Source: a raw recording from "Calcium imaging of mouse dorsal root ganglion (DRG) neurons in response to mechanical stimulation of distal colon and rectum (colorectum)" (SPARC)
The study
The authors image dorsal root ganglion (DRG) neurons of mice while stimulating the attached colorectum mechanically (distension, mucosal shear) and chemically (acidic hypertonic solution, inflammatory soup), to characterise colorectal afferents and locate them among thoracolumbar and lumbosacral ganglia.

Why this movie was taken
It is one of many recordings in a survey of ganglia, not chosen for what it shows. It films the T12 DRG of mouse 20200701 (female, 29.7 weeks, saline group), live ex vivo and still connected to the colorectum. VGLUT2 sensory neurons express GCaMP6f (brighter when calcium rises). The stimulus, read from the file name, is probably graded distension (15 to 60 mmHg steps); onset times are not recorded. Only a small share of a ganglion's neurons serve the colon. Top: widefield fluorescence, reduced in size. Bottom: same field, aligned, showing each spot's rise over baseline relative to its surroundings (black none, white 4%), lightly smoothed; it hides field-wide changes and can light up with focus shifts, movement or debris. Rings or crescents there during shifts are probably dust. 175 frames, one in 12 of 2100, cover about 35 s (timed from this mouse's other recordings); brief events can be missed. Scale not recorded.

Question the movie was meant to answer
Do any neurons in this ganglion change their calcium signal during the recording, and if so where and when?

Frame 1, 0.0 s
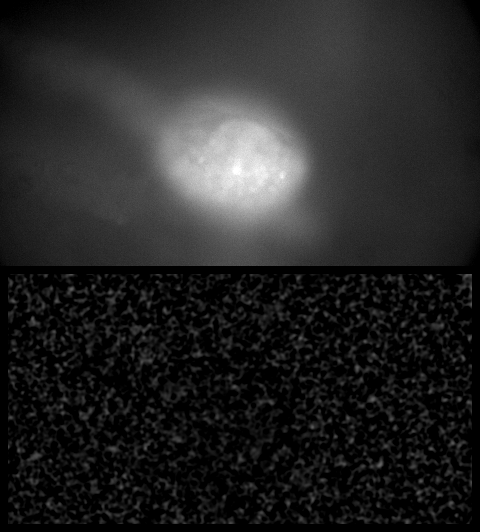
The T12 ganglion holds the cell bodies of sensory neurons whose axons split, one branch running out to body wall or viscera and the other into the spinal cord. A few of them probably reach the colorectum through the splanchnic nerves, whose colonic cell bodies lie in T10 to L1 ganglia (PMC6288476). In such afferents, wall stretch opens mechanosensitive channels at the endings; spikes then travel past the ganglion, and those that invade the soma open voltage-gated calcium channels. GCaMP6f binds that calcium and brightens within tens to hundreds of milliseconds, decaying more slowly, so a cell driven by distension should stand out as a soma-sized spot. Stretch-sensitive fibres elsewhere fire either throughout distension or mainly at its onset, and the steps here probably test such thresholds.

At present the ganglion appears to be at rest. Its VGLUT2 neurons give a dense resting glow, blurred by out-of-focus cells, and fainter nerve or root bundles taper from both ends. One soma near the middle and a smaller one near one end are brightest, which may mean more indicator, higher resting calcium, better focus or poor health; brightness alone does not show firing. The response map has only fine speckle, slightly weaker over the ganglion than off it, so no neuron stands above baseline yet.

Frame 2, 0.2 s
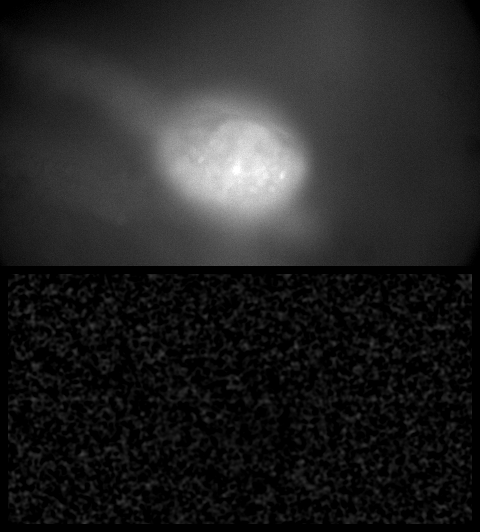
The ganglion's neurons remain at rest over this fifth of a second: no soma-sized spot rises out of the response map, and the speckle has only become fainter, by about as much beyond the ganglion as over it. A change shared by tissue and empty background does not come from calcium entering cells; the raw image is no less noisy, so it probably reflects weaker smoothing at the first frame. The two brightest somata keep their resting glow without standing out in the map, which fits steady differences in indicator load, resting calcium or focus better than ongoing firing.

The interval is long enough for GCaMP6f to begin reporting a burst of spikes, so a strongly driven soma in focus would probably have started to show. Silence here is still weak evidence: distension may not have begun, few T12 neurons serve the colon, and one or two spikes in a deep, blurred cell could stay below the noise.

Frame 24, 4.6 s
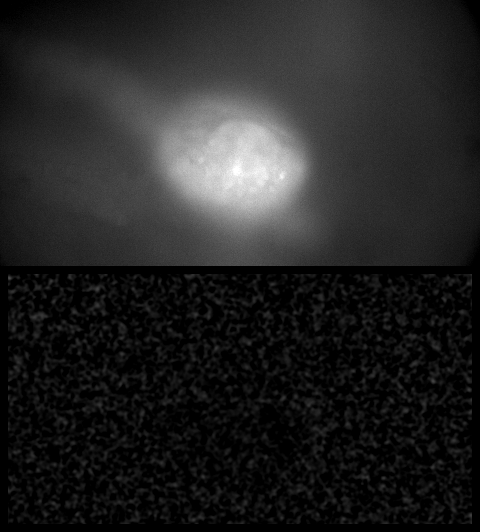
The T12 neurons stay quiet through these four and a half seconds. No soma brightens and then fades in the response map, and the brief faint streaks at about 1 to 2 s lie in a row rather than in the outline of a cell, so they are probably camera noise or dust on the optics. The small somata near one end keep the same contrast against their surroundings, so neither their calcium nor their focus has measurably changed.

This span is several times longer than a GCaMP6f transient usually lasts, so it makes sustained, strong firing by any in-focus soma unlikely. A short burst between sampled frames, or sparse spikes in deep cells, could still be missed. Either distension has not begun, the pressure is still below threshold, or the visible cells mostly serve targets other than the colorectum; these frames cannot separate those cases.

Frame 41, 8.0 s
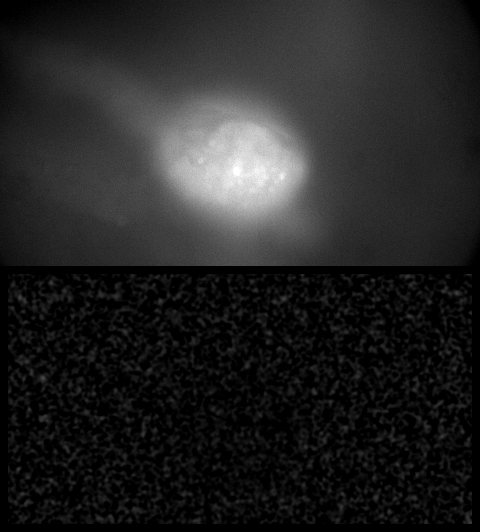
The T12 neurons stay at rest for another three and a half seconds: no soma rises and decays in the response map, and the brightest cells keep a steady glow. The speckle remains slightly weaker over the ganglion than off it. That fits photon noise, which is a smaller fraction of the signal where the indicator glow is strong, so the quiet map over the somata is not hiding behind extra noise.

The same glow has a cost, though. Light from out-of-focus neurons adds to each cell's baseline and dilutes its fractional rise, so a few spikes in a deep soma could still go unseen. Eight seconds without a transient argue against frequent spontaneous bursting in the in-focus cells. This fits sensory neurons that are mostly silent until their endings are stimulated, but whether distension has begun remains unknown.

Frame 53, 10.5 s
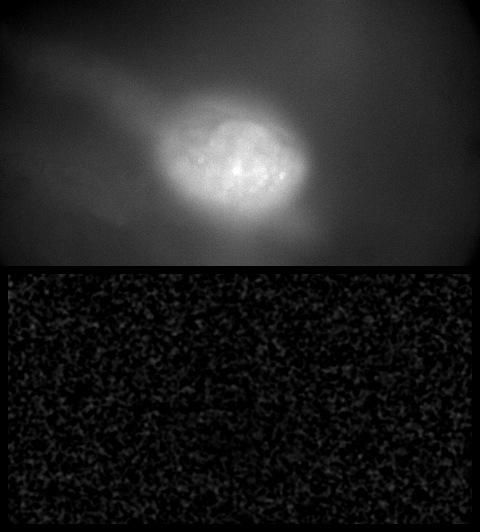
The T12 neurons remain quiet for another two and a half seconds: no soma rises above its surroundings in the response map, and the changing speckle does not persist at any one cell from frame to frame. The map would hide a rise shared by the whole ganglion, but the ganglion's resting glow does not brighten either (it is within half a percent of its starting level), so there is no sign of a large, synchronous calcium entry such as mass depolarisation would cause. The small somata near one end keep their contrast, so focus is holding as well.

The ganglion also stays in place to within a small fraction of a cell's width, so the preparation shows no obvious tug from the attached colon. That does not show that distension is absent, because the gut could fill without pulling on the ganglion. After ten seconds, no visible T12 cell can be identified as a colorectal afferent.

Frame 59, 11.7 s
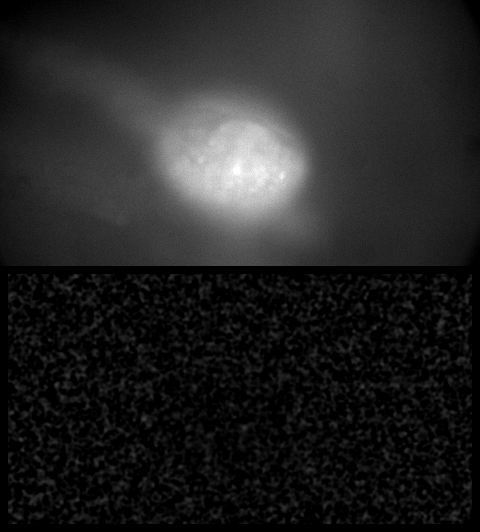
The T12 neurons stay at rest for most of this 1.2 s, but one may be stirring at its end. From 11.5 s a faint, soma-sized spot begins to rise just beside the brightest middle soma, about one cell's width from it and over dimmer tissue. It reaches only about half a percent and is barely above the speckle, so a spike or two in a neighbouring neuron is possible, but a chance cluster of noise is not excluded.

The brightest soma itself does not rise in the map, so the signal is not a change in that cell. The small somata near one end keep their contrast and the ganglion moves by only a small fraction of a cell's width, which argues against refocusing as the cause. Nothing dates the onset of distension, and no colorectal afferent can be identified yet.

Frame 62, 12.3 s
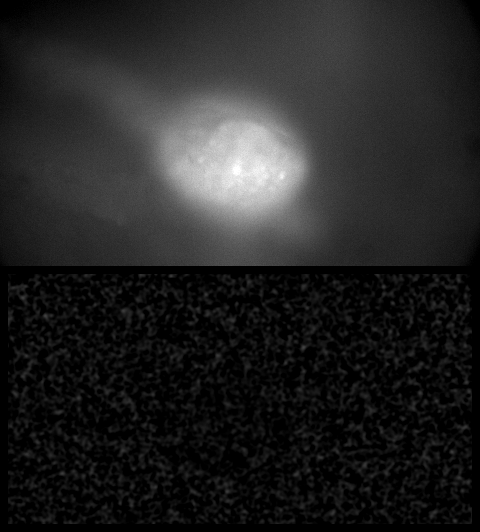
The faint signal beside the brightest middle soma lasts to about 12.1 s and has sunk into the speckle by 12.3 s. It held one place for roughly half a second, about as long as a GCaMP6f transient from one or a few spikes would take to rise and fade, so a brief firing of one neighbouring neuron is possible. At about half a percent it is too weak to stand on its own, and a repeat at the same place would be needed to believe it.

No other soma rises, and nothing builds up from sample to sample as it would in a cell firing steadily, because GCaMP6f unbinds calcium more slowly than spikes arrive in a train. The somata keep their contrast, so a focus change is not a likely source. The ganglion's near silence still does not tell us whether the colorectum is being stretched.

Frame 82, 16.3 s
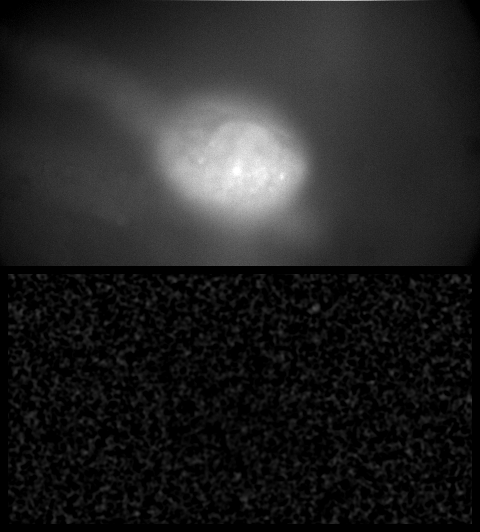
The T12 neurons stay quiet for another four seconds: no soma in the ganglion rises in the response map and holds its brightness across samples. The one fleck that stands out at the end lies well off the ganglion, where there are no cell bodies to fire, and it was absent just before, so it is probably noise or a drifting particle. The small somata near one end keep their contrast, so focus is steady and the silence is not caused by cells drifting out of view.

The recording is now almost half over. If the pressure steps are spread across it, the lower ones may already have passed, and low-threshold stretch afferents, which in other preparations fire at gentle filling, would have had their chance to respond. Their absence would then suggest that this ganglion's visible cells serve other targets or need higher pressure. With the onset unrecorded, this remains a guess.

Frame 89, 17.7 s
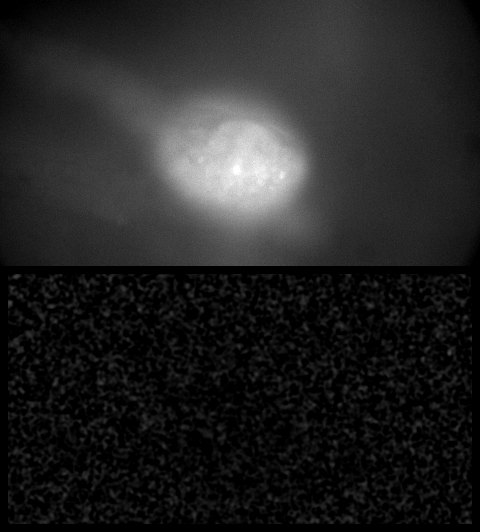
One T12 neuron beside the brightest middle soma probably fires a short burst, the clearest calcium signal so far. A soma-sized spot rises there by 16.5 s, peaks near 16.7 s at a little under 1% and fades by about 17.5 s. A rise over a few tenths of a second and a slower fall are what a few spikes produce as calcium enters and is then cleared. The spot lies about one cell's width from the bright soma and at the same place as the faint rise near 11.9 s, which makes that earlier signal more credible as well.

The fleck well off the ganglion was still there at 16.5 s and gone by 16.7 s; it has no cell beneath it and is probably a drifting particle or noise. The ganglion's displacement is too small, and the local glow too even, to create a spot of this size by movement. Whether stretch or spontaneous firing drove the cell cannot be told.

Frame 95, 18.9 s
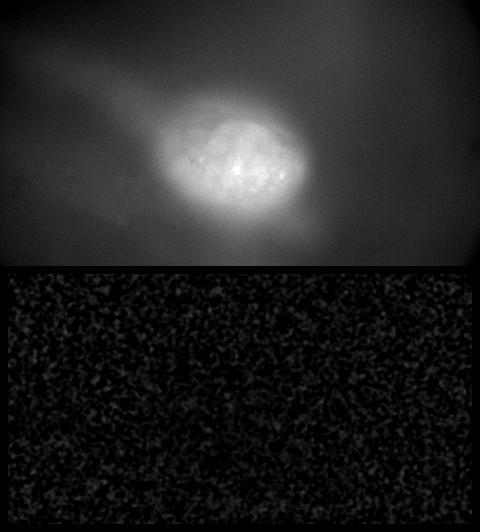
A neuron among the small somata near one end may be starting to take in calcium. A faint spot appears there from about 18.3 s and stays in place through 18.9 s, averaging roughly 0.6% over the last second. It is weak in any single frame, but it holds one position over several samples, whereas noise rearranges. A slow start like this would suit low-rate firing better than a sharp burst.

A second faint, ill-defined patch sits at the ganglion's margin beside the larger nerve bundle, from 17.7 to about 18.1 s. It has no cell outline, and lies where the ganglion's glow falls off steeply, so a slight tissue shift could produce it without calcium entry; I would not count it as a response. The neuron beside the brightest middle soma is silent again. Distension may or may not be under way.

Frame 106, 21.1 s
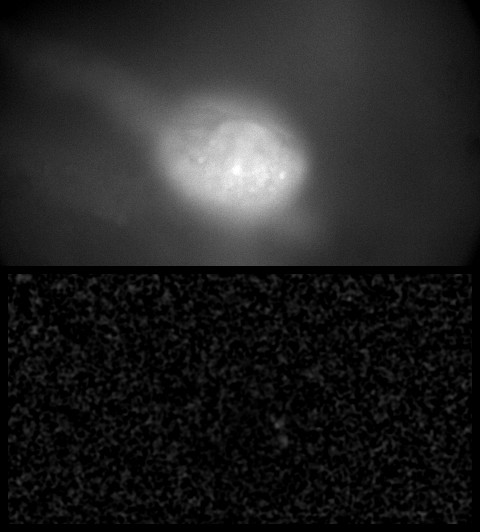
At least two T12 neurons are probably letting in calcium. The slow rise among the small somata near one end becomes a compact, cell-sized spot by 20.1 s, peaks near 20.5 s at a little over 1% and is still present at 21.1 s. From about 20.7 s a second spot rises on the small bright soma itself. Sustained or repeated spiking would do this, because GCaMP6f signals add up. Separately, the neuron beside the brightest middle soma gives another brief, weak rise at 19.3 to 19.7 s, at the same place as near 16.7 s.

Movement is a poor rival: the ganglion shifts by only a few hundredths of a cell's width here, the other small somata keep their contrast, and no dark partner appears beside the spots as it would if a bright edge had moved. A low, delayed rise could mean that pressure has reached an afferent's threshold, but spontaneous firing would look the same.

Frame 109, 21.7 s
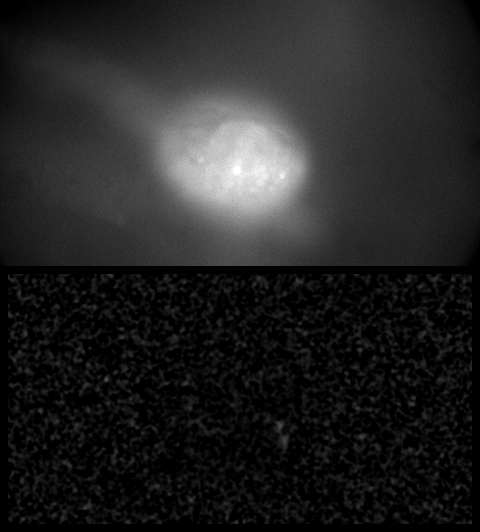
Two T12 neurons near one end keep their calcium raised. The upper spot has now lasted more than three seconds from its faint start, and the lower one about 1 s; both hold their places in every sample, and by 21.7 s they nearly join into one elongated patch. A single spike's GCaMP6f transient should mostly have faded by now (this indicator resolves separate spikes in these ganglia at up to 4 Hz, PMC6513768), so continued or repeated firing is probably topping it up. The gradual climb suits a slowly driven cell better than a single brief burst.

The lower spot lies almost on the small bright soma, which stands out from its surroundings by nearly 1% more than before, while the other small somata nearby do not change. Refocusing should sharpen neighbours at similar depth together, so calcium entry in that one cell is the better reading, though a very local shift in depth cannot be ruled out. A colorectal origin remains unproven.

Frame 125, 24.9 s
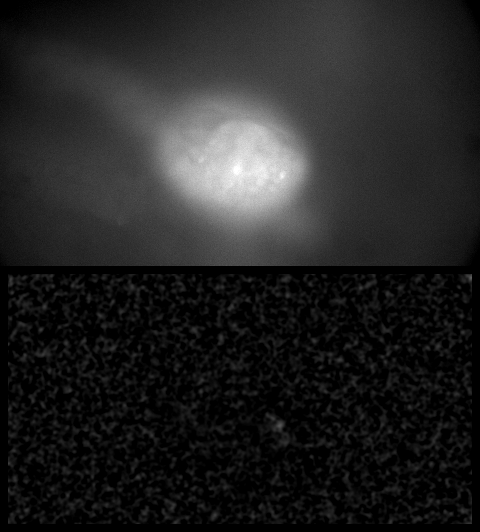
The two T12 neurons near one end hold a calcium plateau. The upper spot has stayed close to 1% above baseline since about 20 s, with small ups and downs and a fresh rise near 24.9 s, as repeated firing would give. The lower signal, over the small bright soma, also stays near 1% until about 24.5 s, then weakens to a faint arc at 24.9 s. Slow maintained firing, as in a slowly adapting stretch afferent, or slow calcium clearance could each hold such a level.

The lower signal has so far lasted a little over four seconds, close to the 5 s distension steps this kind of experiment has used (PMC6513768). That is suggestive only, because pressure was not recorded and the upper cell does not follow the same time course. The neighbouring somata keep their contrast and the displacement remains tiny, so drift does not explain two cells rising and one falling. Nothing links them to the colon yet.

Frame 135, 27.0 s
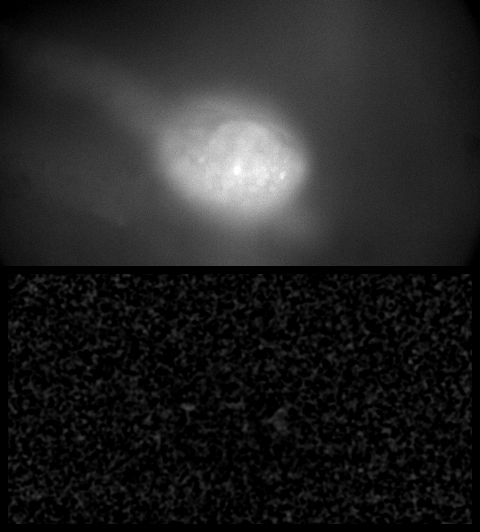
A T12 neuron beside the brightest middle soma fires again, and more strongly than before. A compact, round spot rises from 25.5 s, peaks at 26.3 s at about 1.5 to 2% and has largely faded by 27.0 s. It sits at the same place as the weaker rises near 16.7 and 19.5 s, about one cell's width from the bright soma and over dimmer tissue, and its fast rise and fall fit a short burst of spikes. Movement this small could not make so large a rise there.

Near the other end, the lower neuron's calcium returns to baseline by about 26.5 s. The upper signal persists to 26.6 s, then dims and spreads by 27.0 s into a broader patch reaching toward the ganglion's margin; a second cell there, or a slight tissue shift where the glow falls off, could contribute. The flattened patch toward the larger nerve bundle is a crescent, part of a ring, and is probably dust on the optics rather than a cell. None of these cells can be tied to the colon.

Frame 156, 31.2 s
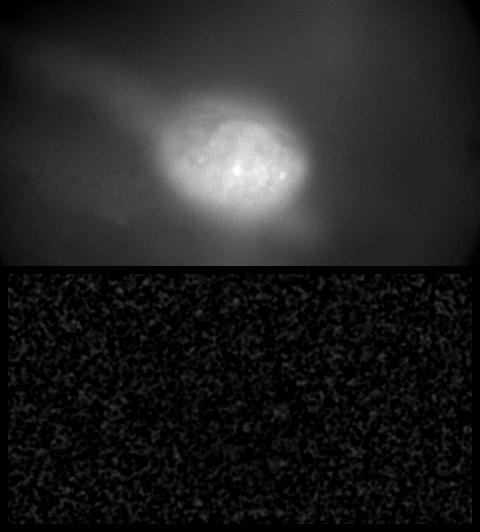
The T12 neurons mostly settle toward rest, with one brief exception. The upper signal near one end fades in steps, still faint at 28.4 s, low at 29.0 s, briefly up again at 29.4 s and lost by about 31 s. The fleck visible at 30.2 to 31.0 s is not the same place: it lies about a cell's width nearer the ganglion's margin, so it may be another cell, or slight tissue shift where the glow falls off steeply.

At 30.8 to 31.0 s the neuron beside the brightest middle soma gives another small rise of somewhat under 1%, in its usual place, weaker again at 31.2 s. That makes a repeatedly firing cell more likely than chance movement. The crescents toward the larger nerve bundle fade and flicker, as dust rings do when the tissue shifts slightly. If pressure was climbing through its highest steps here, no visible neuron followed it with a growing calcium signal, but the timing is unknown.

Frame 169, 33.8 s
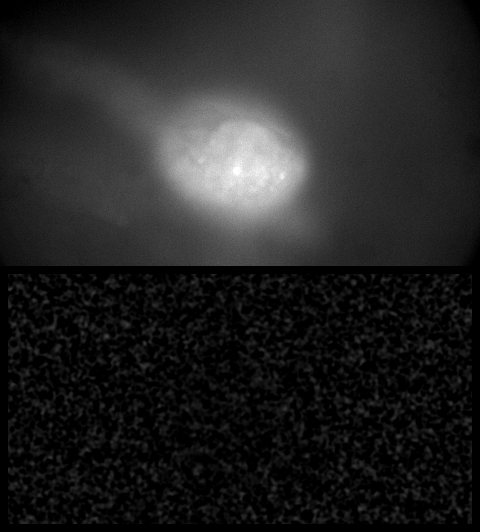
The T12 neuron beside the brightest middle soma fires its strongest burst yet. After the small rise at about 31.0 s, its spot climbs again from 31.4 s, peaks at 31.6 to 31.8 s near 2% and falls by half within about 0.8 s, reaching the speckle by roughly 33 s. A fast rise and slower decay are what GCaMP6f shows when a few spikes let calcium in and the cell then clears it. The spot is round, cell-sized and in the same place as the earlier rises, so one neuron firing intermittently is the best explanation; movement is far too small to make it.

Near one end, the patch toward the margin flickers faintly, most visibly at 33.0 s, with a weak return over the small bright soma from about 31.4 to 33 s. Both are weak, and the first lies where slight tissue shift could contribute. Intermittent bursts without steps do not show distension coding, and spontaneous spikes would look alike.

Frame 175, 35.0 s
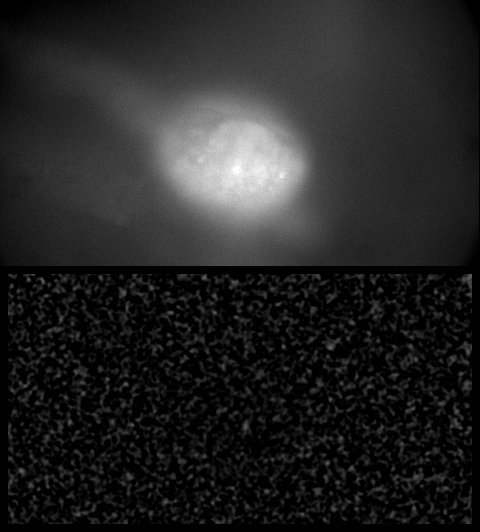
The T12 neurons end the recording largely at rest. In the last two samples a spot appears again beside the brightest middle soma, in the place where that cell fired before. It is stronger than nearly all the speckle over the ganglion but not than the strongest flecks off it, and the recording stops before it could show a decay, so another burst may be starting. Speckle jumps across the whole field in the final frame, as it was strong in the first, probably because smoothing has fewer neighbouring frames at each end.

Across the 35 s, the best evidence for calcium entry is this one neuron, which rises near 16.7, 19.5, 26.3, 31.0 and 31.6 s, and possibly near 11.9 s. Two cells near one end also held slow plateaus of about 1%, from about 18 to 29 s and 20.7 to 26 s. No visible neuron shows stepwise firing, so no colorectal afferent can be identified here. Most in-focus cells probably serve other targets or stayed below threshold, though sparse spikes in deep cells could be missed.

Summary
T12 sensory neurons carry signals from body wall and viscera to the spinal cord. In colorectal afferents, wall stretch opens channels at the endings; spikes that invade the soma let calcium in, and GCaMP6f brightens. Until about 11 s the ganglion was at rest. One neuron beside the brightest middle soma then gave a series of brief, cell-sized rises at one fixed place: a doubtful one near 11.9 s, rises of just under 1% near 16.7 and 19.5 s, one of 1.5 to 2% at 26.3 s, a small one at 31.0 s and another of about 2% at 31.6 s. Among the small somata near one end, a slow rise began at about 18.3 s, held near 1% from 20 to 26.6 s and faded by about 30 s; the small bright soma there rose by about 1% from 20.7 to 26 s. Displacement stayed far below a cell's width, and neighbouring somata kept their contrast, so movement or refocusing does not readily explain these signals. Most other cells stayed quiet to 35.0 s, when a further rise may have been starting beside the middle soma.

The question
Yes, probably: at least one neuron changes its calcium signal. It lies about one cell's width from the brightest middle soma, and its clearest rises are at 25.5 to 26.9 s and 31.4 to 32.6 s, with weaker ones near 16.7, 19.5 and 31.0 s. Two cells near one end are likely but less certain: one from about 18.3 to 29 s (clear at 21.1 and 24.9 s), and the small bright soma from 20.7 to 26 s. Frames at 0.0, 10.5 and 17.7 s show no convincing response. The movie cannot say whether any of them serves the colon, because distension times are unknown. Sparse spikes in deep cells, or events between sampled frames, could be missed.

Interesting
1. The neuron beside the middle soma fires at irregular intervals, from under one to about seven seconds apart, and its two largest rises come late. It may fire spontaneously, or be driven more strongly as pressure climbs. That it is active is fairly sure; the cause is not. Traces from all 2100 frames aligned to a pressure record would test this.

2. The two cells near one end climb slowly and hold a plateau. This could be slow, maintained firing, as in slowly adapting afferents, or slow calcium clearance. The small bright soma's rise lasts about five seconds, the length of a distension step in a published version of this experiment (PMC6513768), but a single match is weak evidence. A slow rise appears at nearly the same place as the upper cell in this mouse's other T12 recording, focused on another layer, so one cell may be active in both, although a shared optical cause is possible. Repeated distension would show whether it follows pressure.

3. The brightest middle soma keeps a high glow without a clear transient of its own. It may express more indicator, hold higher resting calcium or be injured. That it stays bright is certain; the cause is not. Ratiometric calcium imaging, a viability dye and a test depolarisation with potassium would separate these.

